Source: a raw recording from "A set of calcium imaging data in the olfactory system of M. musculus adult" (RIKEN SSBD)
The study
The collection holds in vivo two-photon GCaMP recordings (brighter when calcium rises) from living adult mice, at several levels of the olfactory system. It was made to compare activity during nasal airflow (natural breathing, artificial sniffing or continuous flow) and during odors at several dilutions.

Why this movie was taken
It is one trial of an odor-mixture series. It shows olfactory bulb mitral/tufted cells, inferred to be dendrites in glomeruli; GCaMP variant not recorded. From the file label, the odor is valeraldehyde + amyl acetate at 1:100000 (proportions unknown), with continuous airflow instead of sniff pulses; the odor itself may be pulsed. Stimulus times are not recorded; the first of six presentations is inferred to start at about 48 s. Both panels show the same 509 x 24 µm strip (0.66 µm per displayed pixel). Top: fluorescence, lightly smoothed. Bottom: dF/F against the 41-46 s mean, blurred: black no change, red +30%, yellow +80%, white +150% or more, blue -25%, cyan -50%. 188 frames, 0.106 s apart, each the mean of 3 scans, cover 41.0-60.8 s of 315 s. No motion or bleaching correction; detector offset not subtracted.

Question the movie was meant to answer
Does fluorescence along the strip change around the inferred odor onset under continuous airflow, and if so where, when and in which direction?

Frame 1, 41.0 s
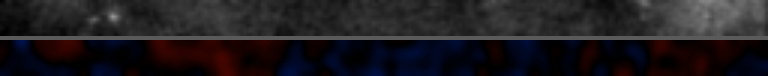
The mitral and tufted cells of the olfactory bulb are idling before odor arrives. Each normally sends one apical dendrite into a single glomerulus, where its tuft receives glutamate from axons of sensory neurons that all express the same odorant receptor. Juxtaglomerular interneurons there shape this input, partly through inhibition, so an odor can either excite or suppress the output cells. GCaMP in the tufts reports calcium entering through voltage-gated channels and glutamate receptors.

This strip, about half a millimetre long, could cross several glomeruli. The brighter, diffuse neuropil at one end is probably a dendritic tuft with much indicator or high resting calcium; the two bright spots near the other end may be small processes or cell bodies. Glomerular borders cannot be drawn from this frame.

The experiment asks what a dilute aldehyde-ester mixture does when continuous airflow removes the sniff rhythm that usually packages odor input into bursts. Steady flow can also drive sensory neurons mechanically and adapt them, so this baseline need not be silent.

Now, dF/F shows only weak, patchy departures above and below the resting mean. Spontaneous activity could contribute, but photon noise or slight brain motion would look the same, so no glomerulus can be called active yet.

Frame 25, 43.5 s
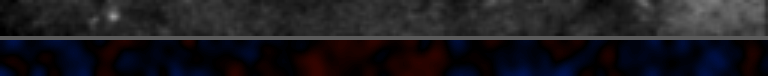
The mitral and tufted cells are at rest, with no sustained calcium change along the strip, but dendrites in the middle stretch rise together and fall again. This patch, roughly 90 µm wide, brightens from 41.3 s, averages about 9% above its mean at 41.5 s, and is gone by 41.8 s. It returns more faintly at 43.0-43.1 s, with a trace left now. The stretch just beyond the two bright spots wavers up by about 5% at 42.3-42.4 s, and the brightly labelled tuft by about 4%, little more than their usual fluctuation.

The middle patch is about as wide as a mouse glomerulus (median effective diameter 78 µm, PMC12686850), so it could be tufts sharing spontaneous input. In slices, external tufted cells burst without odor, and mitral cells with intact apical dendrites show spontaneous slow depolarisations (PMC5776129). That remains a guess for this patch. The bright spots hold their place, arguging against sideways brain motion, though one such rise cannot exclude a small focus shift. The tuft's brightness alone does not mark it as active.

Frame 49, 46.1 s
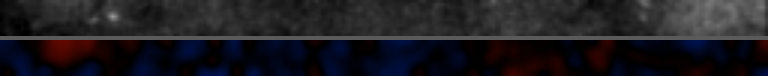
The mitral and tufted cells are still in their pre-odor state, with brief local calcium rises but no lasting shift along the strip. The middle patch strengthens again by 44.0 s, to about 5% above its mean, then drops slightly below it by 44.4 s. Its return to the same place fits spontaneous activity shared by tufts in one glomerulus better than random photon noise, though it remains weak.

A second site appears in the dim neuropil just outside the two bright spots, on the side away from the brightly labelled tuft. Dendrites over about 35-40 µm jump to nearly 15% above their mean within 0.1-0.2 s at 44.7 s and fade over the next 0.1-0.2 s. They jump as far within 0.1 s at 45.6 s, fading over a few tenths of a second, and rise more weakly at 46.1 s. A fast rise and slower fall is the shape a short burst would give through GCaMP. These rises come 2-3 s before the inferred odor onset, so they are probably spontaneous. The bright spots stay in place, which argues against sideways movement but not fully against a focus shift.

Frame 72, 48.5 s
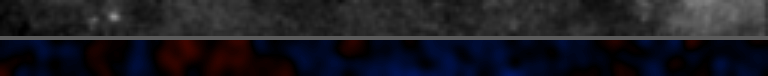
The mitral and tufted cells show no clear odor response yet, half a second after the inferred onset, but dendrites in the patch outside the two bright spots produce another brief calcium rise. They were slightly below their mean from 46.5 s, then jump within one 0.1 s step to about 15% above it at 47.8 s, the strongest rise there so far, and are almost back by 48.1 s. The same patch and the same fast rise and slower fall recur, while the bright spots keep their place. A spontaneous burst shared by one small glomerular region is therefore more likely than photon noise. Equal rises came well before odor, so this one cannot be credited to it.

The bright tuft dips by about 5% at 46.8-47.0 s and recovers, which sets the size of dip that occurs without odor. The middle stretch only wavers within about 6% of its mean. The stretch just beyond the bright spots, toward the middle, averages about 3% above its mean now, within its usual fluctuation. No territory can yet be called a responder.

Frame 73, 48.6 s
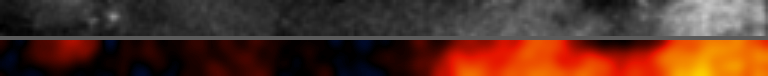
The mitral and tufted cells now respond abruptly and together. Within one 0.1 s step, dendrites over roughly 215 µm, from just past the strip's middle through the brightly labelled tuft, go from slightly below their mean to about 40-75% above it. Odor has probably reached the nose, and sensory axons are releasing glutamate that drives near-synchronous firing and calcium entry.

The rise is strongest in the bright tuft and weaker in the neighbouring stretch. Part of the dim gap between them barely changes, so these may be two glomeruli with different receptors, both sensitive to the mixture. Most of the other half stays near baseline and the two bright spots hold their place, arguing against a lamp change or sideways shift.

The patch outside those spots also brightens, by about 15% on average. Its rises before odor were as large and as fast, so this one may coincide by chance. The stretch just beyond the bright spots averages only about 5% above its mean, too little to call a response yet.

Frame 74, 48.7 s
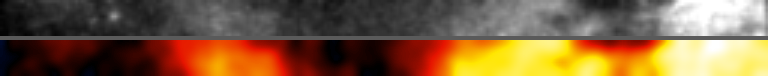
The mitral and tufted cells are still strengthening their response, and a third dendritic territory has joined. An approximately 80 µm stretch just beyond the two bright spots goes from near its mean to about 30-65% above it, one 0.1 s step after the first two. Dim neuropil separates it from the neighbouring responder and stays partly near baseline, which suggests another glomerulus. Its receptor may be less sensitive to this mixture, so its sensory axons could take longer to drive the tuft, but local inhibition could also delay it. With artificial inhalation in other mice, mitral and tufted latencies vary more than sensory input alone explains (PMC6597857).

The bright tuft averages about 130% and its neighbour roughly 75-100%, so calcium is still entering faster than it is cleared. The gap between them rises only partly, and scattered light from both sides may contribute. The patch outside the bright spots is already fading, as after its brief rises before odor, so it is probably not a sustained responder. No territory is clearly suppressed.

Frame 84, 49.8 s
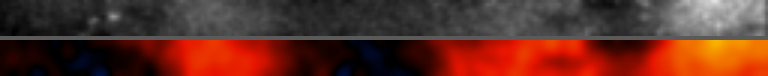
The mitral and tufted cells are pulsing their calcium rather than holding it at a plateau. The bright tuft and its neighbour peak at about 48.8 s, fall by about half by 49.1-49.2 s, and peak again at about 49.4 s. The third territory follows roughly 0.1 s behind: it peaks at 48.9 s at about 120%, falls to about 25% by 49.3 s, and returns to near 100% at 49.5-49.6 s. Its first peak exceeds its neighbour's, which weakens the idea that its receptor is simply less sensitive. By 49.8 s all three have weakened, the bright tuft to about 50% and the others to about 30%.

This repeated order, at an interval of about 0.6 s, probably reflects shared rhythmic drive, with receptor input or local inhibition delaying the third tuft. Continuous flow was meant to remove sniff timing, so residual nasal flow, odor pulsing or external tufted cell bursting could be responsible. Motion explains it poorly: the bright spots stay in place, and a shift would not arrive later at one tuft.

The middle stretch rises by up to about 20% in step, most at its flanks, as scattered or out-of-focus light from the responders would produce.

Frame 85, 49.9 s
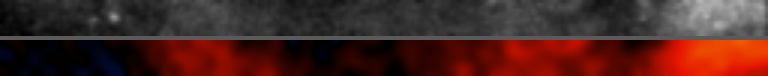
The mitral and tufted cells are in the falling phase of their second calcium pulse, and all three territories weaken within this 0.1 s step. The bright tuft drops from about 50% to 35% above its mean, its neighbour from about 30% to 16%, and the third territory from about 30% to 14%. Excitatory drive has probably paused, through weaker sensory input or inhibition from juxtaglomerular cells, so dendrites clear calcium faster than it enters. None has fallen below baseline, so this is a fading response rather than suppression.

The third territory falls fastest, losing about half its remaining signal in this step as it did in the one before, and its core and flanks shrink roughly in proportion. That steady fractional loss looks like calcium being cleared with little new entry, whereas the bright tuft keeps about 70% of its signal and probably still receives some drive. The two bright spots hold their place, which argues against a general loss of signal. No clear lag shows in this fall, and only another ordered rise would strengthen the case for rhythmic drive.

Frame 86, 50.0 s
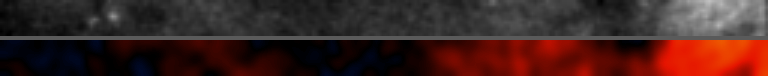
The mitral and tufted cells no longer fall together: dendrites of the third territory come almost to rest while the other two territories nearly stop declining. The third tuft drops from about 14% to 5% above its mean, whereas the bright tuft holds near 35% and its neighbour near 15%. Excitatory drive to the third tuft has probably lapsed, or local inhibition is stronger there, while some calcium entry continues in the others.

The third territory continues much the same rapid fractional fall it has followed since 49.7 s, so this step needs no local focus change. What is new is that the other two level off. Fresh weak input to them, or a slower store of calcium after their larger response, could do this. The third tuft also kept falling after the others had turned near 49.2 s, so its delay may contribute, though one step is weak evidence. Faint dips around it are within flicker, so suppression is still not shown.

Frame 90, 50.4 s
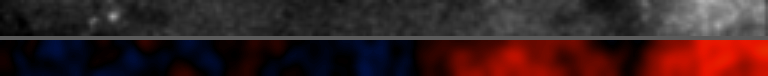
The mitral and tufted cells do not produce a full third pulse, but the two responding territories toward the bright end pause in their decline before it resumes. The neighbour gains a few percent, from about 15% to 19% at 50.1-50.2 s, and is back near 15% by 50.4 s; the bright tuft holds near 35% until 50.1 s, then falls to about 26%. At the earlier spacing a new rise was due around 50.0 s, so this shoulder may be a faint third cycle of the same drive. Odor input may be ending or adapting, leaving only weak excitation that slows the decline.

The third territory shows no such shoulder and is at its mean from 50.1 s. Its slip to about 3% below at 50.2-50.3 s is within its resting fluctuation and has gone by 50.4 s. Inhibition after the response could do this, but nothing that small can be separated from noise, so suppression remains unproven.

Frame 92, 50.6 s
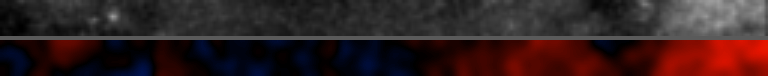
The mitral and tufted cells are letting their odor-evoked calcium decline, and both territories still raised lose signal together. Dendrites of the neighbour fall from about 15% to 10% above their mean, and the bright tuft from about 26% to 21%. Clearance has probably outpaced entry in both, with the bright tuft staying higher because its response was larger or weak sensory input lasts longer there. The neighbour loses a somewhat larger fraction, which is compatible with two separately driven glomeruli but too small a difference over two steps to show it. The dim gap between them is again near baseline.

A focus shift across the whole strip explains this poorly, because the non-responding neuropil does not darken further and the bright spots hold steady. The third territory stays mixed around its mean rather than sinking, so its earlier dip looks even less like sustained suppression. The patch outside the bright spots rises briefly by under 10%, resembling a weaker version of its rises before odor. No full third pulse has appeared.

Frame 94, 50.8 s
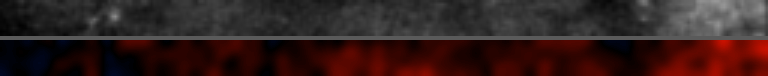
The mitral and tufted cells are near the end of this response, and the bright tuft and its neighbour keep draining. The bright tuft falls from about 21% to 14% above its mean, and the neighbour from about 10% to 6%, so calcium clearance is probably outpacing whatever sensory input remains in both.

In the opposite direction, neuropil in the middle of the strip climbs from about its mean to roughly 10% above it over about 100 µm, mostly in the last 0.1 s step. This is the stretch whose dendrites rose and fell together before odor, and the present rise is about as large, so another spontaneous burst in one glomerulus is the likeliest reading. It comes long after the main response, when the odor territories are falling, so an odor response cannot be claimed. The third territory edges up to about 5%, too little for a third pulse and close to its resting fluctuation; its place at or above the mean again argues against sustained suppression.

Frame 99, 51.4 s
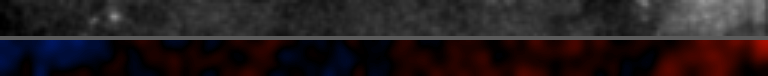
The mitral and tufted cells let most of their remaining calcium drain away, with the bright tuft the last to keep a clear signal. Its dendrites hold at about 15% above their mean until 51.2 s, then ease to about 8% by 51.4 s, with a narrow rim at the tuft's outer edge still near 15%. Weak sensory input had probably been slowing the decline. The neighbour sinks to about 4%, and the third territory is close to its mean.

The middle stretch peaks at about 11% at 51.0 s and fades through 51.2-51.3 s to its mean. A sharp rise, a decay over a few tenths of a second and a place it has used before fit a short spontaneous burst there better than noise.

Dendrites outside the two bright spots sit about 4% below their mean. Inhibition by juxtaglomerular cells is possible, but between its brief rises this patch also lay 3-4% below before odor, because the reference mean includes those rises. Suppression is not shown.

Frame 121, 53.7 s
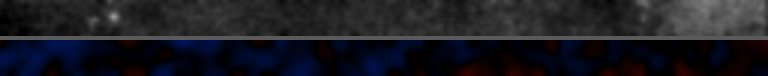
The mitral and tufted cells complete their return to rest, as calcium drains from the two territories that were still raised, while the middle stretch produces another brief rise of its own. Dendrites of the bright tuft fall unevenly from about 8% above their mean to 4-9% at 52.5-52.7 s, and reach it by 53.7 s; the neighbour fades alongside from about 4%. A narrow rim at the tuft's outer edge stays 10-15% raised to about 52.7 s, but it lies at the image border, where slight motion matters. This slow tail, with no new pulse, probably reflects waning input plus calcium clearance and GCaMP unbinding.

At 53.4 s dendrites across about 80 µm of the middle stretch jump from about their mean to 8% above it within one step, and are back by 53.6 s. The responding territories do not rise with it, so this again looks like a spontaneous burst confined to one probable glomerulus.

The patch outside the bright spots stays 3-6% below its mean for most of this time, little beyond its quiet level before odor, so glomerulus-specific inhibition is not shown.

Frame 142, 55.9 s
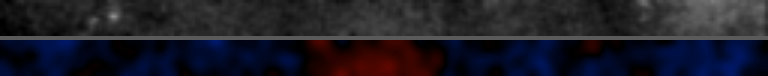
The mitral and tufted cells stay at rest after the odor response until dendrites in the middle of the strip brighten together at the end. This stretch, roughly 90 µm wide, sits about 2-5% below its mean until 55.8 s, then jumps to about 7% above it, and higher at its core, within one 0.1 s step at 55.9 s. Its edges are fairly sharp, and it is the same place that rose before odor, at 50.8 s and at 53.4 s. Such recurrence makes it probably one glomerulus whose tufts burst spontaneously, perhaps led by external tufted cells, rather than an odor responder.

Over the last 0.3 s the bright tuft goes from about 3% above its mean to about 6% below. Lateral inhibition between glomeruli could produce such opposite changes, but the tuft dipped almost as far before odor, at 46.9 s, without any rise in the middle, and one frame cannot show that the dip lasts. The third territory's weak rise at 54.8-55.0 s is within its resting fluctuation and is no new pulse.

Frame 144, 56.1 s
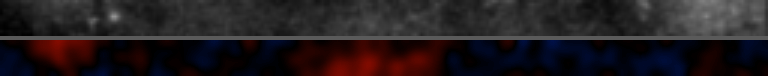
Dendrites at two separate sites now hold raised calcium, while the three odor-responding territories stay near rest. The middle stretch keeps its rise, at about 8-9% above its mean and more at its core. One 0.1 s step after it appeared, the roughly 40 µm patch outside the two bright spots jumps from about 5% below its mean to 15% above, then eases. Third-territory dendrites between them stay just below their mean, so the activity did not visibly spread across.

Both sites have risen before in the same places and with the same sharp onset, and the outer patch's rise also shows in the raw fluorescence. Separate spontaneous bursts in two glomeruli are probable. Shared weak input is possible, but renewed odor drive is unlikely with the earlier responders quiet.

The bright tuft's dip has recovered by 56.1 s, while the middle stretch is still raised, which weakens the case for lateral inhibition between them.

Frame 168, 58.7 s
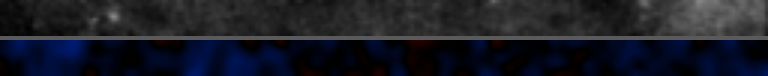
The mitral and tufted cells end both spontaneous-looking rises within half a second and return to rest, with no second odor response. By 56.5 s dendrites of the middle stretch have fallen from about 8% above their mean to about their mean, and the outer patch has faded a step or two earlier. That speed suits short bursts: odor-evoked calcium in the third territory fell about as fast after its first peak. The near-simultaneous ends leave shared weak input possible.

The bright tuft then dips by about 5% for roughly 0.4 s, from 57.0 to 57.3 s, and recovers. Brief inhibition could do this, but an equal dip occurred at 46.9 s before odor, so it cannot be tied to the response.

The middle stretch is low at 57.0 s, then wavers around its mean. The outer patch is about 5-7% below its mean at 58.3-58.7 s and the third territory about 5% below in the last frame. The dips are patchy and reach sites that never clearly responded, long after the odor response, so inhibition is not shown; slight bleaching, noise or the quiet between bursts could account for them.

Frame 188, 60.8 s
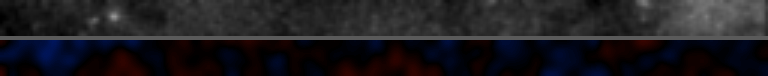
The mitral and tufted cells remain at rest, with no second odor response by the end of this clip. Dendrites of all three responding territories stay within about 5% of their pre-odor mean.

The dips do not deepen. The third territory is close to its mean from 59.0 s. The middle stretch sinks about 5-6% at 59.4-59.6 s and is at its mean by 60.8 s, and the outer patch returns to its mean at 59.6-59.7 s before dipping again. Bleaching would not reverse, so it can explain only the slight overall dimming; photon noise, small focus changes or the lull between spontaneous rises are likelier for these swings.

Over the whole clip, the clear odor-linked change is excitation: three probable glomeruli rise at 48.6-48.7 s, pulse twice and drain by about 53.7 s, despite continuous airflow. No sustained suppression is shown. One presentation cannot by itself establish whether the third tuft's lag or the pulsing is reproducible.

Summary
Mitral and tufted cells send apical dendrites into glomeruli, where sensory axons excite them and juxtaglomerular interneurons shape that input. GCaMP reports the resulting dendritic calcium. From 41.0 to 48.5 s these dendrites showed only brief, weak rises, mainly in the middle stretch and in the outer patch beyond the two bright spots. At 48.6 s, dendrites in the bright tuft and its neighbour brightened within one 0.1 s step. A third territory, beside the bright spots, followed at 48.7 s. Calcium peaked at about 95-140%, dipped at 49.1-49.3 s, rose again by about 49.4-49.5 s, and fell with at most a faint shoulder at 50.1-50.2 s in place of a third pulse. The third territory was back at rest by 50.1 s, while the bright tuft drained until about 53.7 s. Sensory glutamate release probably drove the rise, and waning drive plus calcium clearance the decline. The middle stretch rose again at 50.8-51.0, 53.4 and 55.9-56.3 s, and the outer patch at 56.0 s. No second odor response appeared by 60.8 s.

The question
Yes: fluorescence rises strongly about 0.6 s after the inferred onset, in three territories that are probably separate glomeruli. The frames at 48.5, 48.6 and 48.7 s show the onset, 49.3-49.6 s the second pulse, and 50.4-53.7 s the decay. The bright spots move by less than half a micrometre, which argues against sideways motion, and the quiet stretches argue against a lamp change. A small rise in the middle stretch during the response fits scattered light. Dips of about 5% came and went, before odor as well as after, so no sustained suppression is shown. A companion continuous-flow trial with the same two odorants shows the same three territories, the same order and the same two pulses. The movie answers where, when and in which direction clearly, but the cause only partly: onset is inferred and no air-only trial was compared. Because detector offset was not subtracted, amplitudes should not be compared closely between territories.

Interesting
1. The response pulsed twice, about 0.6 s apart, despite continuous airflow, and the third territory lagged by about 0.1 s. Both features recur in the companion continuous-flow trial, so I am fairly sure of them. The interval matches the artificial sniff period of the series, yet the tuft shows no such rhythm before odor here, whereas under periodic airflow it does. Residual airflow rhythm, odor pulsing or local circuit rhythm could cause the pulses; the cause is unknown. Record nasal pressure, respiration and odor concentration, and compare all six presentations.

2. The third territory returned to rest over two seconds before the bright tuft, falling by about half per 0.1 s. Stronger local inhibition, faster receptor adaptation or simply a smaller calcium load could explain it. I am fairly sure of the difference, not of its cause. Image sensory axon terminals alongside the dendrites, vary concentration, and block inhibition locally.

3. The middle stretch and outer patch brightened repeatedly outside the odor response, at almost the same time at 55.9-56.1 s. The same two stretches show brief rises in the companion trials, at different times, and the bright spots' contrast does not follow them. They are probably glomeruli bursting spontaneously, perhaps through external tufted cells, which burst without odor in slices (PMC5776129). My confidence in local activity is moderate to good, in its source low. Use a calcium-insensitive second fluorophore to exclude focus shifts, no-odor trials with the airflow on and off, and glutamate receptor blockers.

